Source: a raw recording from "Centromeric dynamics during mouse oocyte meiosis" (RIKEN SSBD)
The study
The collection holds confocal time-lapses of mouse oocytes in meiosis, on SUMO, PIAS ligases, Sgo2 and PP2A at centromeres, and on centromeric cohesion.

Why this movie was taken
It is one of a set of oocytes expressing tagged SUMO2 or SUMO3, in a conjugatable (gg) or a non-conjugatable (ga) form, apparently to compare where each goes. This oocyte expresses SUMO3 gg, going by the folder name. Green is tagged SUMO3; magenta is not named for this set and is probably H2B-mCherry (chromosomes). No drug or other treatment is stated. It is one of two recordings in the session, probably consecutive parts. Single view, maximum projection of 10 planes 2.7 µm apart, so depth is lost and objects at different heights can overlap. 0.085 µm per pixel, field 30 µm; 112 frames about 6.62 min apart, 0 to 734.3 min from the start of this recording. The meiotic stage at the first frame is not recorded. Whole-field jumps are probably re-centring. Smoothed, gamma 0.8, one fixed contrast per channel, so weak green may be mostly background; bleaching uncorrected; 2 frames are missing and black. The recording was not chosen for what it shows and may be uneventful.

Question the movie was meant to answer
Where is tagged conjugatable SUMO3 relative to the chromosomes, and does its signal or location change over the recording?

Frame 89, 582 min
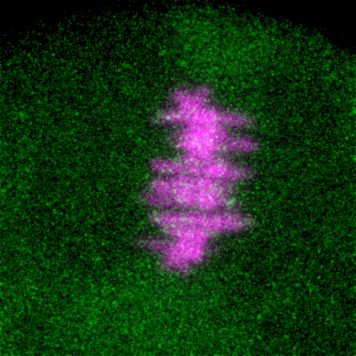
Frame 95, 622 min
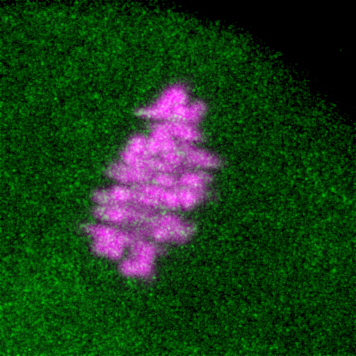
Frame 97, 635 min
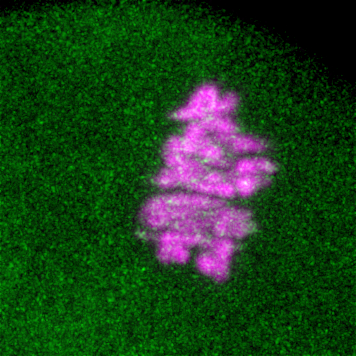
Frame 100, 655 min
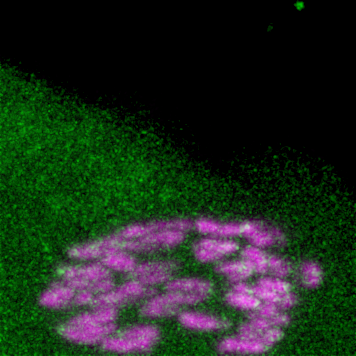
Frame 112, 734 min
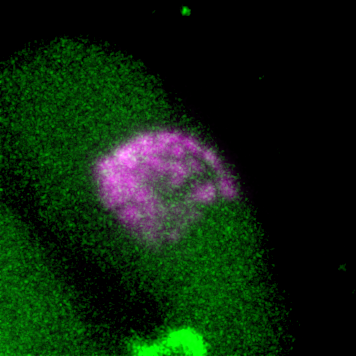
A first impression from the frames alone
Tagged SUMO3 loads broadly onto chromosomes late in metaphase I, peaks through anaphase I, then declines. Seen: SUMO3 over the bivalents is no higher than nearby cytoplasm at 483 min. It is about 1.25 times it by 503-509 min, 1.4 at 582 min, 1.55 at 642-648 min, about 1.6 at 675-681 min and about 1.25 at 734 min. The plate was already nearly edge-on at 463-483 min without enrichment, and the chromosome label does not rise in step, so neither orientation nor bleed-through explains it well. The rise starts roughly 150 min before homologues part, so it is not triggered by separase. Comparison already in the summary: a second gg oocyte behaves alike and the ga oocyte shows almost no excess. Inference: a conjugation-dependent, cell-cycle-timed SUMO3 wave along whole chromosomes, perhaps as CDK1 activity rises or SUMO proteases lose access.

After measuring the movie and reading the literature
SUMO gathers on oocyte chromosomes around first division
In all four mouse eggs examined that carried the attachable form of the small protein tag SUMO, it became brightest on the chromosomes within about 100 minutes after the first meiotic split began, with a weaker and less certain rise before the split, while two eggs with the non-attachable form showed no such pattern.

Two limits come first. Single optical sections, depth-matched controls and perturbations were not available, and only one of the two non-conjugatable oocytes divided. The roughly 150-minute lead was found in one of four conjugatable oocytes.

Within those limits, the observation stands. In the main oocyte, with homologues parting between frames 99 and 100, SUMO3 on chromosomes relative to the near ring rises from 1.14 at 200-150 min before anaphase to 1.49 in the last hour. Against the brightest nearby cytoplasm it reaches parity only 120-90 min before, peaks at 1.38 and falls to 1.11 on the border-side chromatin.

A ring ratio is a weak test. Non-conjugatable SUMO2 shows 1.23 and as much excess per red as the main movie in late metaphase I, yet the picture is a rounded glow across the spindle zone, not chromosomes. I therefore measured whether fine green detail follows red. In the main movie this correlation climbs from 0.01 to 0.36 just before anaphase and 0.55 afterwards. In the dividing ga oocyte it stays between -0.03 and 0.05 from -240 to +230 min despite brighter green.

All four gg oocytes (two SUMO3, two SUMO2) peak after anaphase onset, at correlation 0.46-0.66; the three followed for 150 min fall to ratios of 1.16-1.20, though some correlation persists in both SUMO2 oocytes. The rise before anaphase is less secure. Correlation exceeds its null in the last 40 min in four of four, but brighter images raise correlation. After normalising for brightness the rise is clear in both SUMO3 oocytes, weak in one SUMO2 oocyte and absent in the other.

Could the projection have made this? A maximum projection overlaps chromosomes and the plate turned edge-on before the rise, so it may have advanced the apparent onset, as may floor clipping of weak green. It is unlikely to have made the post-anaphase peak, which the dividing ga oocyte, projected alike, lacks. The sampled stills at the top are excerpts, but every frame was measured.

What is seen is a wave in tagged SUMO that needs the conjugatable form; covalent attachment, targets and triggers are untested. The dominant rise follows anaphase onset, so rising CDK1 is an unlikely driver (inference).

The source, very probably Ding et al. 2018, names a post-anaphase SUMO pathway; I read it only through a citing paper. The nearest paper opened stains endogenous SUMO-2/3 on mouse chromosomes from pre-MI through anaphase I. What may be new is the live timing of a pre-anaphase build-up, and these data support it only modestly.

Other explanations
1. Depth/visibility and noise: brighter green lowers noise and so raises correlation. For: green dims then brightens in most oocytes, the main plate turns edge-on near frames 64-71, and the normalised slope hardly rises before anaphase in SUMO2gg L18. Against: both ga oocytes become far brighter with no chromosome-shaped signal. Explains the whole wave: 0.05; explains much of the pre-anaphase part: 0.35.
2. Spindle-zone glow read as chromosome signal. For: SUMO2ga gives ring ratio 1.23 and excess/red 0.127 this way, equal to the main movie's 0.132 in late metaphase I; 3ga gives 1.10-1.15. Against: in gg the spindle halves are dim and fine detail follows chromosomes. 0.05 for the wave.
3. Rising tag expression. Against: gg L21 cytoplasm stays at about 24 when the chromosomal signal has fallen. 0.05.
4. Bleed-through or compaction. For: red rises at telophase (L13 about 120 to 190). Against: green rises far more, then falls; ga shows nothing. 0.03.
5. Reference in dim spindle halves. This moves the apparent onset earlier; it does not remove the rise.
6. Non-covalent binding that also differs between gg and ga: not testable here.

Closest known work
NEAREST OPENED: PMC11496499, endogenous SUMO-2/3 in fixed mouse oocytes, on chromatin after GVBD, on chromosomes at pre-MI, MI and anaphase I, on arms at MII. Same: chromosomal SUMO2/3 before and during anaphase I. Differs: fixed stages, signal already present at pre-MI, no timed wave. What is left as new is only the live timing of a pre-anaphase build-up, and that is not secure. Its pre-MI signal also speaks against the idea that chromosomes lack SUMO until late metaphase I: tagged SUMO may simply be below detection then.
Ding et al. 2018 (not opened; no PMC copy found): probable source; post-anaphase SUMO pathway.
PMC12436617 (opened): cites Ding; no SUMO timing of its own in the passages read.
PMC8206635 (opened): review citing Feitosa 2018 for SUMO2/3 at MI and MII centromeric regions in mouse oocytes; static.
PMC4268692 (opened): worm mitosis, GG versus GA; chromatin SUMO rises at metaphase and falls in anaphase, where here it peaks afterwards.
PMC6138424 (opened): worm oocytes, SUMO on ring complexes then spindle microtubules; differs in place and timing.
PMC4616058 (opened): SENP3 location in mouse oocytes; possible regulator only.
PMC8629431 (opened): no mention of SUMO found.
PMC9913629 (abstract only): SUMO-Aurora B at human mitotic centromeres declines from anaphase.

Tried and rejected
Ring ratio and excess/red alone: rejected as specificity tests, because SUMO2ga matches the main movie in excess/red before anaphase.
Profile across the plate: no consistent end peak, so end patches rest on eye only.
Measurements against the reading: normalised slope in SUMO2gg L18 is flat before anaphase (0.0013, 0.0011, 0.0014, then 0.0044); SUMO2gg L21 is not monotonic (correlation 0.13 at -420..-300, 0.05 later, 0.21 just before; slope 0.0020, 0.0014, 0.0019, 0.0028); its correlation remains 0.25-0.29 at +130..+230 and L18's 0.21 at +170..+230, so the fall is incomplete by that measure; SUMO3ga gives 0.08 at -420..-300, above its null maximum of 0.04 (all). In SUMO3gg L13 the near-ring ratio is 0.45-1.12 before anaphase with very low green, and chromosomes stay below the brightest cytoplasm until anaphase (0.67).
SUMO2gg L18 pre-anaphase ratios failed; in a check they are 1.0-1.4 at only 1-3 grey levels of 255.
SUMO2ga values in a check were truncated after -240 min in the printout; the later part is read from the plot.
Anaphase frames differ by 1-2 between checks, so times carry about 15 min of error.
No projection-free check was possible.

